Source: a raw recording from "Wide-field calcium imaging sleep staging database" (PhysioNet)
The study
A collection of GCaMP recordings from 12 mice, taken at 16.81 Hz and divided into 10 s epochs that the authors scored as wake, NREM sleep, REM sleep or artefact. It pairs cortex-wide calcium imaging with sleep staging.

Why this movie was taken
It is one minute of one recording among many, picked to hold a change of state if there was one, not for what it shows; it may be uneventful. It is a single live widefield view of the whole dorsal cortex; front appears to be up. Grey level is the processed GCaMP signal: mid-grey baseline, white +2.0%, black -2.0%, black outside the brain. One contrast is used throughout. Authors' scores: 0-10 s REM; 10-30 s awake; 30-60 s NREM. The 504 frames cover 0-60 s (about 0.12 s apart), each the mean of 2, enlarged 4-fold. Single cells are not resolved. The whole-brain mean appears to have been removed, so shared slow waves are hidden and regions can look opposed. GCaMP variant, genotype and scale are not given; no stimulus is mentioned.

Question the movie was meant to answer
Does the spatial pattern or timing of cortical calcium signal differ between the scored states, and if so where and when?

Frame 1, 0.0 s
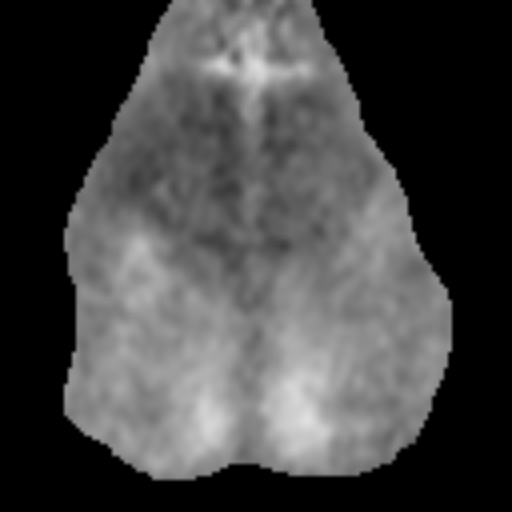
The dorsal cortex of a mouse is being filmed through GCaMP, which brightens when calcium enters active neurons. Each point pools many cells and their processes, so the signal reports local population activity, smoothed over tenths of a second or more by the indicator. From front to back lie the frontal and motor areas, the somatosensory areas to the sides, and the visual areas, with retrosplenial cortex along the posterior midline. Callosal and thalamic connections normally keep the two hemispheres similar, while brainstem and basal forebrain modulators set the state. Wake and REM usually favour desynchronised, regional activity and NREM slow waves; the recording asks whether these patterns differ here as REM gives way to wake, then NREM.

The mouse is now in scored REM. Its cortex is divided front to back: frontal and motor areas lie below baseline in both hemispheres, while posterior medial cortex, probably retrosplenial and adjoining visual areas, is clearly raised on both sides. Other widefield studies report strong retrosplenial activation in REM, which fits, but one frame cannot establish it. With the whole-brain mean removed, the frontal deficit may be only relative. The bright cross at the front follows the midline and the frontal-olfactory border, so it is probably signal from large veins rather than neurons.

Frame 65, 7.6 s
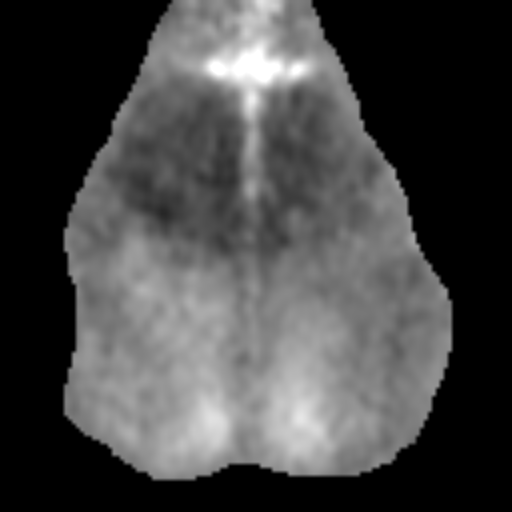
The REM pattern holds for these 7.6 s: frontal and motor cortex stays below baseline while posterior medial cortex stays about 0.7-1.1% above it in both hemispheres, with only modest flicker. This persistence suggests a sustained REM network state rather than one passing wave, although shared slow waves would be hidden by the mean removal. The frontal deficit flickers without a steady trend in one hemisphere, and deepens slightly in the other over the last two seconds. Its posterolateral edge in the first hemisphere is darkest at 4-5 s and then eases. That slanting edge stays in place, so it may follow a boundary between motor and somatosensory areas, or a fixed vessel.

The largest net change is vascular. The midline sinus and the frontal-olfactory veins brighten over about three seconds and stay bright, with the sinus easing by 7.6 s. Cerebral blood volume rises strongly in mouse REM, but arterioles dilate over tens of seconds (PMC7758068), so this quicker rise is probably a fluctuation in blood volume or oxygenation left by imperfect haemoglobin correction, or a product of mean removal. The same residue could contribute to the frontal darkening, so that cannot be read simply as neurons falling quiet.

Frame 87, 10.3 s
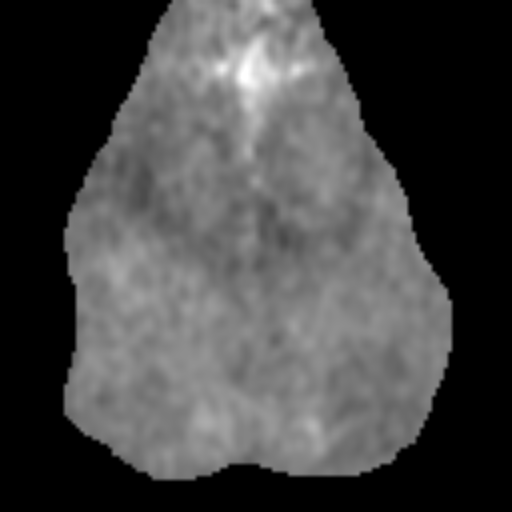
The REM pattern weakens by about half over roughly two seconds, as the mouse reaches the scored switch to wake. Frontal and motor cortex recovers first and unevenly: by 8.9 s a patch within each hemisphere is returning toward baseline, while the lateral edge and the medial motor strip stay low. By 9.8 s the low strip extends back along the midline, probably into anterior retrosplenial cortex, and the posterior medial areas have lost nearly half of their excess signal. At 10.3 s front and back are nearly level, but only for about 0.1-0.2 s, so this levelling is a flicker rather than proof that the REM map has ended.

This bilateral order could mean that arousal drive, probably noradrenergic and cholinergic, begins to re-engage motor cortex as the retrosplenial REM activity falls. Mean removal means part of each change could mirror the other. The change starts before 10 s, but epoch scoring cannot place the awakening that finely.

The midline sinus signal also retracts forward and weakens. Blood volume falls within seconds on waking from REM in mice (PMC7758068), so this may contribute, although it would not readily explain the discrete frontal patches.

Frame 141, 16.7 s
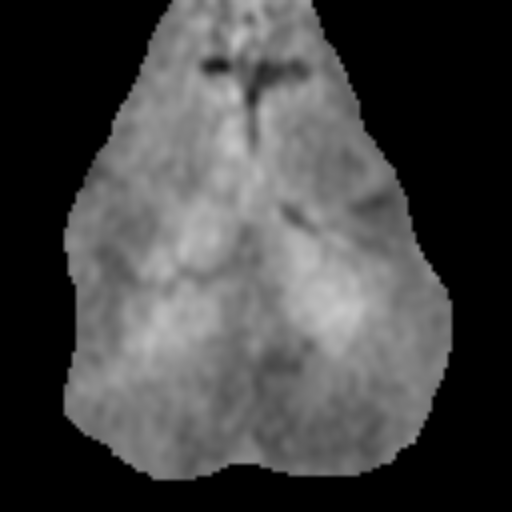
The REM map comes back after the scored awakening, and gives way only gradually to brief bilateral activations of the middle of the cortex. At 10.5 s frontal-motor cortex is again well below baseline and posterior medial cortex about 0.9% above it, almost exactly as in REM. The posterior medial excess then declines and is gone only by about 15.5 s. The retrosplenial REM network may outlast the scored switch, or the mouse may still have been in or near REM early in this epoch.

Meanwhile paired patches rise from about 12.5 s and peak near 13.5 s in both hemispheres, probably somatosensory limb and trunk areas with adjoining parietal cortex. They fade over the next two seconds, then return by 16.7 s, broader and farther forward medially. Sensory feedback from body movement after waking is a likely cause, but no behaviour is recorded here. Frontal cortex approaches baseline only by 16.7 s, when posterior medial cortex drops below it. Mean removal may exaggerate this opposition.

The midline sinus brightens along its length, then darkens within about a second, as do some cortical veins. One frontal vein had already darkened at 13.5 s, so both patch episodes coincide with vessel changes. Brain motion or rapid blood-volume shifts could explain these, and may contaminate nearby cortex.

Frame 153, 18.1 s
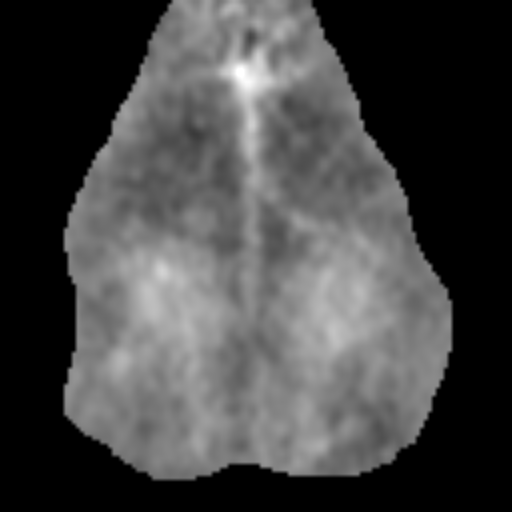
The waking mouse's second somatosensory-parietal activation peaks and then declines, mainly in the hemisphere that leads. That hemisphere reaches about 1.4% at 17.2 s and falls to 0.6% by 18.1 s, while the other goes only from about 0.8% to 0.65%, so the two end nearly matched with both still raised. This rise and fall suits a volley of sensory or movement-related input, shared across the callosum or arriving on both sides. The lopsided peak may mean that one side of the body was more engaged, which is a guess.

The midline sinus and its tributary veins darken along their length by 17.2 s, then turn bright by 18.1 s. Such a fast reversal is quicker than ordinary neurovascular coupling, so body movement that shifts the brain or squeezes venous blood is more likely.

Frontal and motor cortex drops well below baseline as the veins brighten, mostly after 17.9 s. REM showed the same pairing, strengthening the suspicion that blood signal or mean removal contributes to the frontal deficit.

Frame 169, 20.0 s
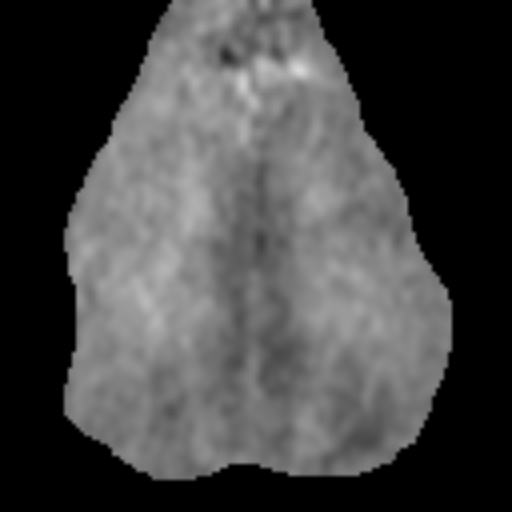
The waking cortex moves from a front-back contrast to a medial-lateral one. The somatosensory-parietal activation dies away unevenly: one hemisphere is nearly level by 18.7 s, while a focus in the other lasts until about 19.1 s, as if local activity outlived the shared input. Frontal and motor cortex stays low until about 19.1 s, then recovers over less than a second, with one hemisphere leading. By 20.0 s a low strip follows the midline from medial motor into retrosplenial cortex, with lateral areas slightly raised, resembling the strip at 9.8 s as REM ended.

The sinus and frontal veins stay intensely bright from 18.5 to 19.4 s, then fade sharply, and part of the midline turns dark. Frontal recovery again accompanies venous fading, so blood signal or mean removal probably contributes. Recovery in one hemisphere begins while the sinus is still bright, however, so a common vascular signal may not explain it all; local neural activity or uneven blood drainage could.

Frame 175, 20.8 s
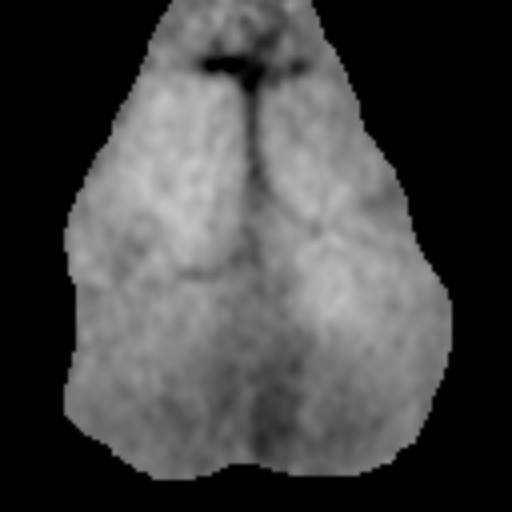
The waking cortex now tips toward the front, reversing the REM pattern: frontal and motor areas rise above baseline while retrosplenial and adjoining visual cortex sinks. One hemisphere's frontal cortex brightens first, clearly by 20.4 s, and the other follows by 20.5 s. A somatosensory-parietal patch stays raised mainly in that second hemisphere. This could be brief motor engagement in the awake mouse, but no movement record is available to test it.

The frontal-olfactory veins darken from 20.2 s, followed by the midline sinus and its tributaries by 20.5 s. Frontal cortex again moves opposite to the veins, so simple spillover of venous signal is unlikely. Mean removal offers another explanation: if calcium rose across much of the cortex, subtracting that rise would make vessels, which share little of it, look dark. The rapid vein reversals I attributed to movement or squeezed blood may therefore partly be hidden global neural activity.

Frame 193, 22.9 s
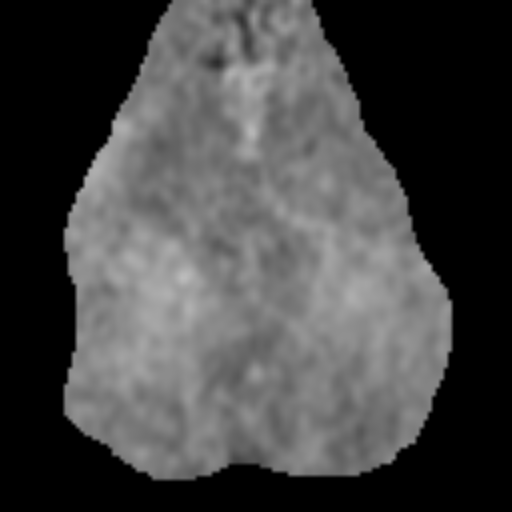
The waking cortex shifts its raised activity from front to middle, then returns almost to level. Frontal and motor cortex is still high at 21.1 s, mainly in the hemisphere that led. By 21.8 s paired somatosensory-parietal patches dominate, stronger in the other hemisphere, which already held a raised patch. They persist at 22.2 s as frontal cortex fades, weaken by 22.5 s and leave only faint remnants at 22.9 s. Motor engagement followed by sensory feedback could produce this order, but that is a guess without a movement record.

Retrosplenial and visual cortex stays low until about 22.2 s, then recovers as the patches fade. The sinus and its tributaries are darkest at 21.8-22.2 s, and the dark signal collapses by 22.9 s, leaving the front of the sinus slightly bright. Vein darkening also accompanied the 17.2 s activation. This repeat strengthens the idea that mean removal exposes a broad cortical calcium rise, with posterior areas sharing it least, though movement-driven blood shifts remain possible.

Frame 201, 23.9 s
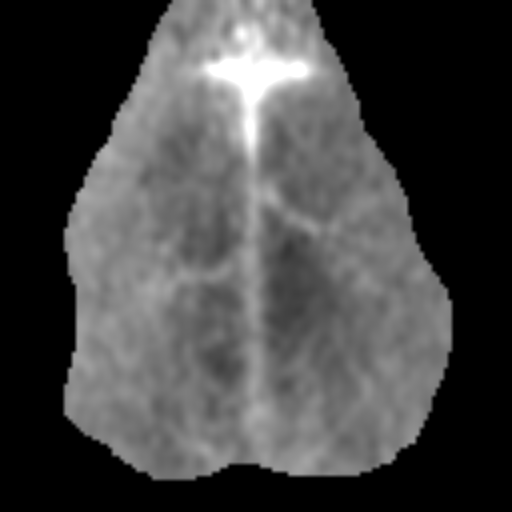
The waking cortex falls into a medial-lateral contrast after the paired somatosensory-parietal patches fade. From 23.3 s, a low zone flanks the midline from medial motor into anterior retrosplenial and medial parietal cortex, while lateral areas stay near or slightly above baseline. It deepens to 23.9 s mainly in one hemisphere; the other's frontal-motor deficit is strongest at 23.3 s and then partly eases. This may be medial areas quieting after the activation, but mean removal leaves only their relative level.

The sinus, frontal-olfactory veins and a tributary in each hemisphere brighten abruptly between 23.0 and 23.3 s, and the front ones stay intense. A broad calcium fall exposed by mean removal would produce this, as could a rapid blood shift.

Veins were also bright in REM, yet posterior medial cortex was about 1% above baseline then and lies close to baseline now. Vein brightness therefore does not fix the cortical pattern, which makes the REM retrosplenial excess harder to dismiss as vascular residue.

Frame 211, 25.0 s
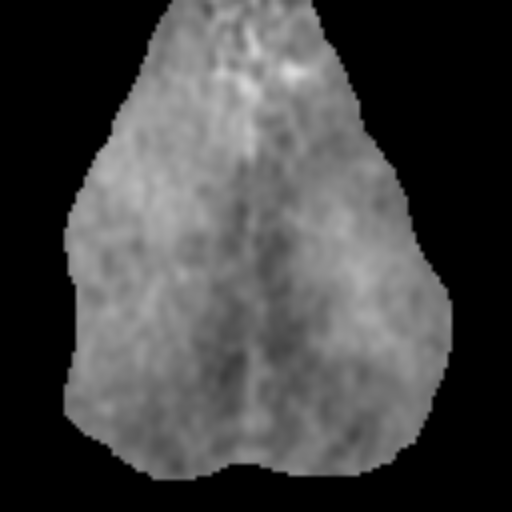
The waking cortex begins another activation, probably a broad one. For most of this second the medial deficit holds, easing at 24.7 s but remaining on one side at 24.8 s. Then, within about 0.2 s, lateral cortex rises in both hemispheres. The hemisphere whose frontal deficit was already easing rises mainly in frontal-motor and anterior somatosensory areas; the other rises farther back, in lateral somatosensory cortex. Retrosplenial and visual areas sink below baseline. This uneven onset could reflect movement or whisking in the awake mouse, which is a guess.

The frontal-olfactory veins and sinus fade gradually until 24.8 s, then lose most of their signal during the same 0.2 s. Such a sudden step is too fast for ordinary neurovascular coupling but suits a broad calcium rise exposed by mean removal; a movement-driven blood shift remains possible. At 20.0 s, too, a low midline strip and fading veins preceded frontal activation, so this may be a recurring waking sequence.

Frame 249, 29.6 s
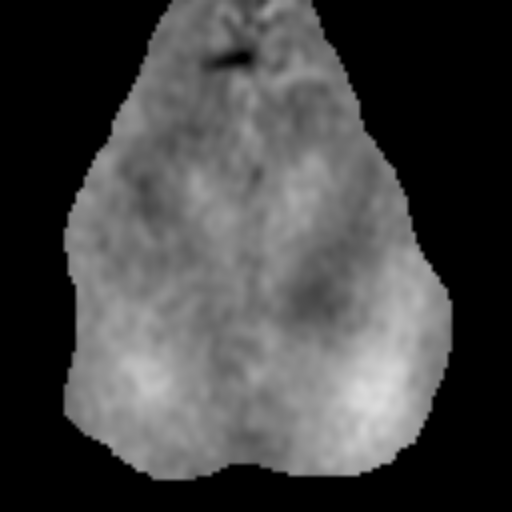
The waking cortex sustains its longest frontal activation so far, then breaks into uneven regional activity just before scored NREM. One hemisphere leads at 25.8 s with a frontolateral focus, and frontal-motor cortex is raised on both sides by 26.6-27.3 s, while retrosplenial cortex stays low. The sinus and frontal veins are dark throughout this period, again consistent with a broad calcium rise exposed by mean removal.

The cortex is closer to level at 28.0 s. At 28.9 s, the leading hemisphere's frontolateral area is raised while the other's somatosensory-parietal area dips. By 29.6 s that frontolateral area has fallen, and posterolateral cortex, probably visual and adjoining association areas, rises on both sides, more strongly in one. Such rapid shifts could reflect sleep onset and local slow waves, but brief waking activity fits too.

One frontal vein is dark at 29.6 s while the sinus is near neutral or bright. Mean removal alone cannot explain that mismatch; local blood change or motion probably contributes.

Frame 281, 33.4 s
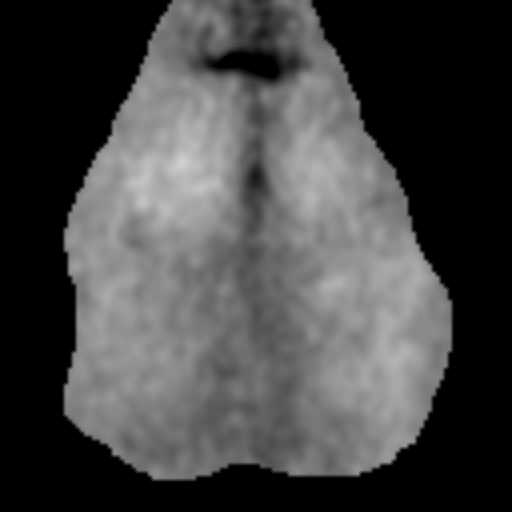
The cortex enters scored NREM with quick pulses of regional activity rather than a sustained map. As the posterolateral excess recedes, paired somatosensory-parietal patches rise at 30.0 s. At 30.4-30.5 s the posterolateral excess returns on both sides, with compact paired patches in medial frontal-motor cortex, probably secondary motor, and these recur at 30.8-30.9 s with a parietal dip mainly in one hemisphere. The somatosensory-parietal patches come back at about 31.9 and 32.5 s, reaching about 0.6%, and sink near or below baseline between pulses.

Pulses this brief, rising together in both hemispheres roughly 0.6-1.2 s apart, suit NREM delta-range up-states shared through the callosum. Waking activity before about 28 s changed more slowly. Without EEG the match remains a guess, and mean removal hides whatever the whole cortex shares.

By 33.4 s frontal-motor cortex rises on both sides, more in one, while retrosplenial cortex falls. The sinus is already dark at 32.8 s, before this contrast is clear, so a broad calcium rise probably started first and then became frontally weighted. The same map occurred in wakefulness, so the map alone does not distinguish NREM; the fast pulsing does so better.

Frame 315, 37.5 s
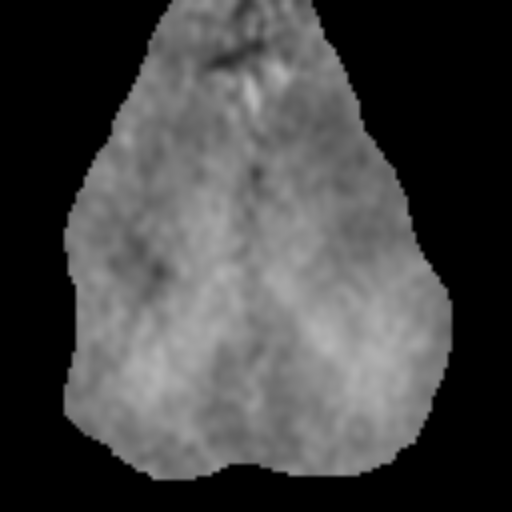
The sleeping cortex trades activity between frontal-motor and parietal areas, with the strongest frontal burst just before the map tips toward the back. The first rise is nearly gone by 34.1 s. At 34.7 s paired patches appear in medial frontal-motor cortex, as at 30.9 s, now together with posterolateral patches on both sides. A frontolateral focus follows at 35.4 s in the hemisphere that was stronger at 33.4 s, and by 36.1 s frontal-motor cortex is raised on both sides while retrosplenial cortex dips. This fades by 36.7 s. Paired motor patches then surge to about 0.7-0.8% at 37.2 s over a low parietal cortex, and are gone within about 0.3 s. At 37.5 s frontal and lateral somatosensory areas lie low, and parietal and lateral visual areas are raised in both hemispheres.

A NREM slow wave travelling from front to back could produce this ending. The flip is very quick for GCaMP, however, and mean removal turns a rise at the back into an apparent fall in front, so it may be alternation rather than travel.

The frontal-olfactory vein stays dark while the front of the sinus is bright from 34.1 to 35.4 s. As at 29.6 s, mean removal alone cannot explain opposite vessel signals, so local blood change or motion probably contributes.

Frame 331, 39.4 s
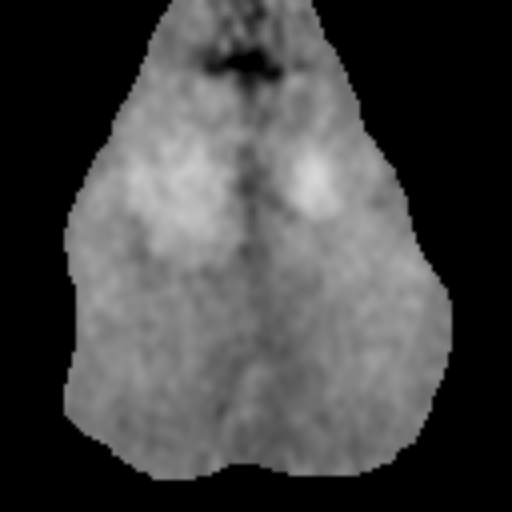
The sleeping cortex alternates every few tenths of a second between parietal-somatosensory and frontal activity, and ends frontally weighted. Parietal cortex dips in one hemisphere at 37.7-37.8 s. By 38.1 s paired medial patches, probably limb and trunk somatosensory cortex, rise with posterolateral cortex while frontal areas stay low. At 38.5-38.6 s the parietal dip is back on the same side, and the opposite hemisphere's frontolateral cortex rises at 38.8 s. This fades by 39.0 s, when the dip side's posterolateral cortex is raised. By 39.4 s both motor areas are active, broadly on the first side and as a compact focus on the other, with retrosplenial cortex low.

Successive parietal rises about 0.7-0.9 s apart suit delta-range NREM up-states, partly shared through the callosum. Activity here shifts from back to front and between hemispheres, which weakens the simple front-to-back wave I suggested.

The sinus loses its bright front and darkens along its length by 38.8 s, staying dark while the map changes. A broad calcium rise exposed by mean removal, or a slower blood change, may underlie these local events.

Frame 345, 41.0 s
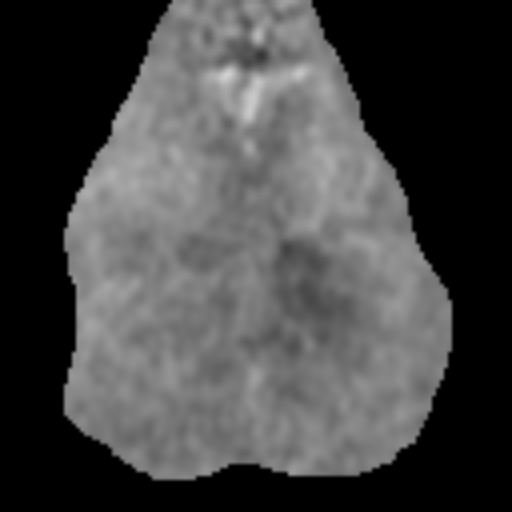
The sleeping cortex lets its paired motor activation go and ends with a local dip, probably a down-state. The compact motor focus fades by 39.6 s. That is fast for GCaMP, so calcium in the surrounding cortex may have risen to meet it, with mean removal erasing the difference. The broader activation in the opposite hemisphere lingers frontally, leaving a frontolateral focus at 40.2 s, while the compact focus's hemisphere is raised farther back, in lateral somatosensory and parietal cortex. Both are almost level by 40.4 s.

By 40.8 s medial parietal and adjoining somatosensory cortex sinks below baseline in that second hemisphere, and deepens by 41.0 s with only a weak counterpart opposite. Synchronous local silence in NREM would suit this, though similar dips occurred in wakefulness.

The sinus stays dark until about 40.2 s, then fades, and its front turns bright by 41.0 s. This suggests that a broad calcium rise ended and gave way to a fall deepest in parietal cortex; a blood change remains possible.

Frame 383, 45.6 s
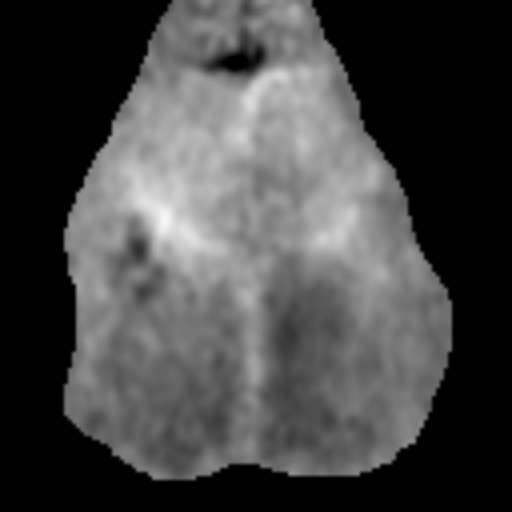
The sleeping cortex deepens its parietal dip, recovers, then repeats it in the same place. By 41.7 s the dip is strong in one hemisphere, about 1.2% below baseline, and half as deep opposite, while paired motor and anterior somatosensory patches rise in front. Activity is next raised frontolaterally in the less affected hemisphere (42.6 s), then farther back in somatosensory-parietal cortex on both sides (43.3 s). This order suits a front-to-back slow wave, though it does not show continuous travel. The map is near level at 44.0 s, the dip returns at 44.9 s, and by 45.6 s frontal-motor cortex is strongly raised over low posterior cortex. Alternating NREM down- and up-states could produce this cycle.

Small dark spots in one lateral somatosensory area, faint since about 35 s, stand out by 42.6 s and persist through these changes beside a sharp bright line. In REM the same spots were brighter than their surroundings and the line was dark. A fixed surface vessel or a small shift of the brain is therefore likelier than neuronal silence.

The sinus and its tributaries brighten with both dips, as expected if cortical calcium falls broadly. At 45.6 s, however, the frontal-olfactory vein is black beside a bright sinus, implying a blood or motion contribution.

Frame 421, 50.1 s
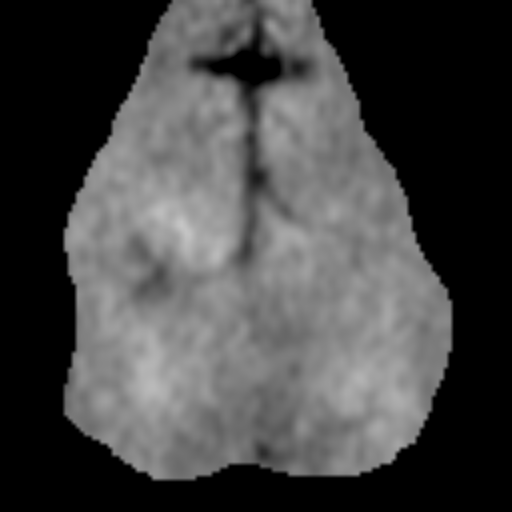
The sleeping cortex runs through two front-first activations about four seconds apart, each ending in a broader rise. Frontal-motor cortex stays raised at 46.3 s while parietal and lateral visual cortex recover towards baseline. By 47.8 s the back has sunk again, and at 48.5 s the dip is strongest in the parietal cortex of the same hemisphere as before. Motor and anterior somatosensory cortex rises again by 49.4 s, more in the opposite hemisphere; by 50.1 s posterolateral cortex is raised on both sides and the front is nearly level.

The sinus darkens at 46.3 and 50.1 s, as activity reaches the back, and brightens in front at 47.8-48.5 s during the dip. This suits NREM up- and down-states spreading backward, with mean removal exposing the shared rise, and partly restores the front-to-back wave doubted at 39.4 s. Waking activity also moved from front to middle, however, and blood changes could contribute.

The lateral somatosensory spots persist through both cycles, still favouring a vessel.

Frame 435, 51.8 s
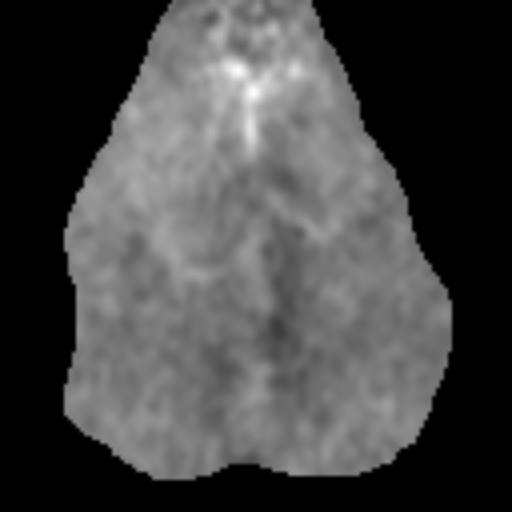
The sleeping cortex sustains its broad activation for about a second, then drops out of it, probably moving from an NREM up-state to a down-state. A somatosensory band in one hemisphere stays raised until 50.9 s, while retrosplenial and medial visual cortex lies low, most clearly at 50.7 s. A posterolateral focus, probably lateral visual cortex, appears opposite at 50.9 s and weakens by 51.2 s. The map is nearly level by 51.5 s. At 51.8 s medial motor, parietal and retrosplenial cortex is low, mainly in the hemisphere opposite the somatosensory band. A similar medial strip occurred in wakefulness, so it does not identify NREM.

The sinus and frontal-olfactory veins lose their dark signal from 50.9 s and turn bright in front by 51.5 s; a frontal tributary also reverses. This suits a broad calcium fall exposed by mean removal, though rapid blood shifts remain possible.

The lateral somatosensory spots weaken together with the band beside them during this reversal, so the band's sharp edge may share their fixed vascular or motion source rather than being purely neuronal.

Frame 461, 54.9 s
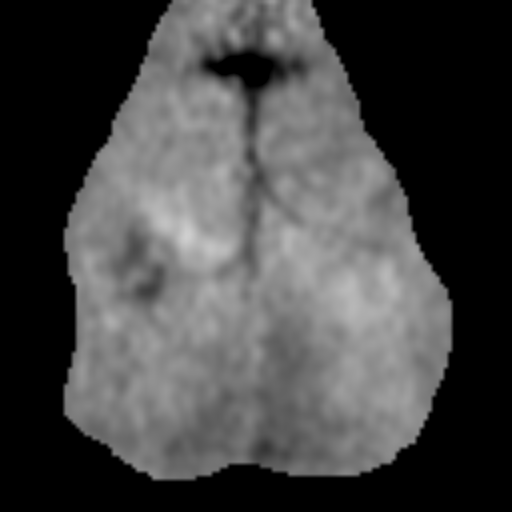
The sleeping cortex holds its low phase for about 1.5 s as two parietal dips, then climbs into another broad activation. From the medial strip, parietal cortex in the hemisphere favoured by earlier dips sinks to about -1% by 52.4 s. It partly recovers while a motor patch in front of it is darkest at 52.8 s, then sinks again at 53.3 s to -1.1%; the opposite side falls about half as far. Recovery begins opposite, where the somatosensory band rises from 52.8 s and peaks near 54.4 s; lateral somatosensory-parietal cortex on the dip side follows by 54.4-54.9 s. The sinus and its tributaries swing from intensely bright to dark from 53.3 s, consistent with a broad calcium rise exposed by mean removal.

These parietal dips recur roughly every 3-5 s. A single NREM down-state is usually shorter than this low phase, and its two troughs 0.9 s apart favour clustered down-states, or slower waxing and waning of activity with faster pulses on top.

The lateral spots return beside the rising band while the sinus is still bright. Spots and band keep their fixed shapes and change together, suggesting a local vascular or motion effect, so the band alone is weak evidence for early neuronal recovery.

